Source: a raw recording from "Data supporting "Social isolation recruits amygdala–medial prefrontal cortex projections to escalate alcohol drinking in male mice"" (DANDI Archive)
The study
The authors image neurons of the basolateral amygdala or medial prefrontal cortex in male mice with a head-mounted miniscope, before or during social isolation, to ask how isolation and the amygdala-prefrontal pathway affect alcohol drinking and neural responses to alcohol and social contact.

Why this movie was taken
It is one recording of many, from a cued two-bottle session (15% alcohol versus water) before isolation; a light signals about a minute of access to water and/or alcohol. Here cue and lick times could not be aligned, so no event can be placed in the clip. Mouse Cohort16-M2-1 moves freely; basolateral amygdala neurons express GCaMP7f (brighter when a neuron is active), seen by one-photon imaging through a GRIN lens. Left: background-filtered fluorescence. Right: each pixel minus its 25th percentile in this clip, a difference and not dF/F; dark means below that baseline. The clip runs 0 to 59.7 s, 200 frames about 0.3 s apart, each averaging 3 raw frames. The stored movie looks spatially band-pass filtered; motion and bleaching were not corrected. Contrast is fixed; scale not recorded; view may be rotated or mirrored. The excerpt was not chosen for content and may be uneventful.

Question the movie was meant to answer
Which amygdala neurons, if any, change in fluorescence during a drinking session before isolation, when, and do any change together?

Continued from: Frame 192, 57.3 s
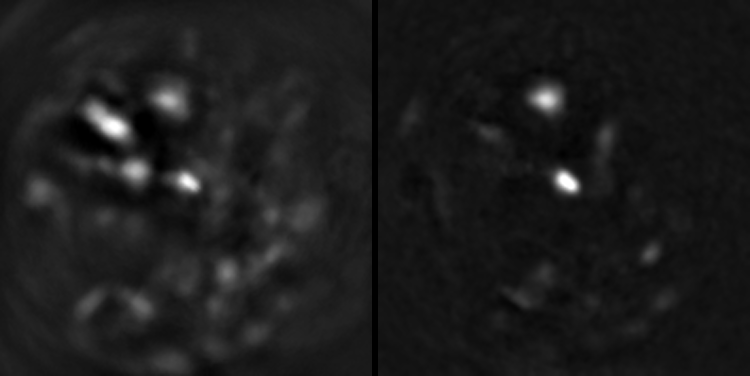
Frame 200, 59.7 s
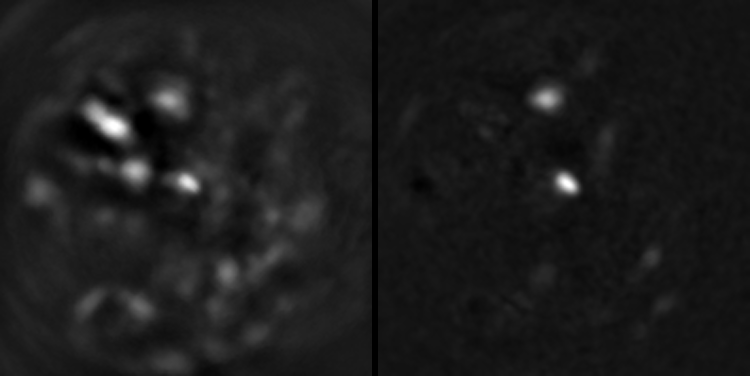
The network ends the clip winding down, and even the central neuron, still the leading cell, is past the peak of its third episode. Its centre remains near the display limit at 59.7 s, but the clipped area has shrunk steadily since 57.3 s to a small remnant, so extrusion now outpaces calcium entry. The slow fall resembles the start of its earlier declines. The broad source's core dims gradually throughout, fitting slowing firing. The far-side source and the narrow source beside the diffuse signal also fade, so no new leader emerges.

The edge source drifts below baseline, back toward the level it held at the start and near 22 s, so it has probably just returned to rest. The brightest cell's faint gain breaks into streaks by 58.5 s, supporting movement there. A weak signal near the patch at 59.7 s appears too late to judge.

Over the minute, the central neuron and the broad source's core fire in repeated, partly overlapping episodes, with others recruited selectively. Onsets bunch into several small groups, near 24, 30.5, 34.5, 36 and 54 s, more than random timing would give, so some common drive is likely. The members change from group to group, so no stable ensemble is shown, and none can be tied to cue, alcohol or water.

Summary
Basolateral amygdala principal cells are known from other work to fire sparsely under strong local inhibition (PMC3391683). Calcium enters with each spike train, brightens GCaMP7f, and is then pumped out. In this minute a few neurons dominate. The central neuron starts near 2.7 s, stays high to about 6.6 s and clears by about 21 s. Its second episode rises from 24 to 25.8 s and declines into the low 40s; its third starts at 54 s, peaks near 57 s and is still strong at 59.7 s. The broad source rises at 0.9 to 3 s and rests from about 9 to 24 s. A compact core, probably one soma, climbs from 24 s, leads from about 28 s, fades to 43 s, rises briefly at 44.7 s and leads again from 49 to 56 s. The compact neuron beyond the diffuse source fires repeatedly, near 8, 11, 33, 48 and 54 s, and the far-side neuron near 24, 27, 35, 44 and 52 s. Most transients take about 2 to 5 s to halve, longer than GCaMP7f needs after visual responses in cortex (about 0.3 s, PMC10060165), so firing probably tapers or calcium clears slowly. The brightest cell shows mainly tissue movement, which is most widespread at 16.5 to 17.7 s.

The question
The movie answers this partly. It shows clearly which sources change and when: the central neuron (bright at 33.3 and 59.7 s, dark at 50.1 s) and the broad source's core (dark at 17.7 s, bright at 33.3, 50.1 and 59.7 s) change most, with smaller changes in the compact, patch, edge, far-side, diffuse and narrow sources. Some do change together: three to four separate sources turn up within about a second near 24, 30.5, 34.5, 36 and 54 s, while steadily bright sources do not. This bunching exceeds what shuffling each onset by a few seconds produces. The edge and far-side cells rise together three times, but also separately, and among so many pairs this could be chance. The partners vary, so common drive is likely but no stable ensemble is shown. Movement, out-of-focus overlap and clipped peaks limit the timing. Without cue or lick times, nothing can be linked to alcohol, water or drinking.

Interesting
1. The central neuron alternates between episodes lasting many seconds and quiet periods, and at 49.5 to 53.7 s its signal is about a tenth below its earlier resting level. It may switch between firing and suppression. I am fairly sure of the episodes, less sure of suppression: looking dark here means only being below the clip's 25th percentile, and focus could contribute. Motion-corrected, deconvolved traces, then recordings from identified cells, would test this.

2. Recruitment comes in small groups with changing members. A common input that reaches different cells each time, depending on their recent firing and local inhibition, could produce this. I am moderately sure of the bunching in this clip, and unsure of its cause or generality. Repeating the onset test over whole sessions with cue, lick and head-movement times, then silencing interneurons or long-range inputs, would test it.

3. The brightest cell has high steady fluorescence but no convincing transient. It could be inactive with abundant indicator, tonically active, or unhealthy. I am moderately sure it lacks large transients, but not why. Responses to a strong stimulus, and histology for indicator-filled nuclei, could separate these.

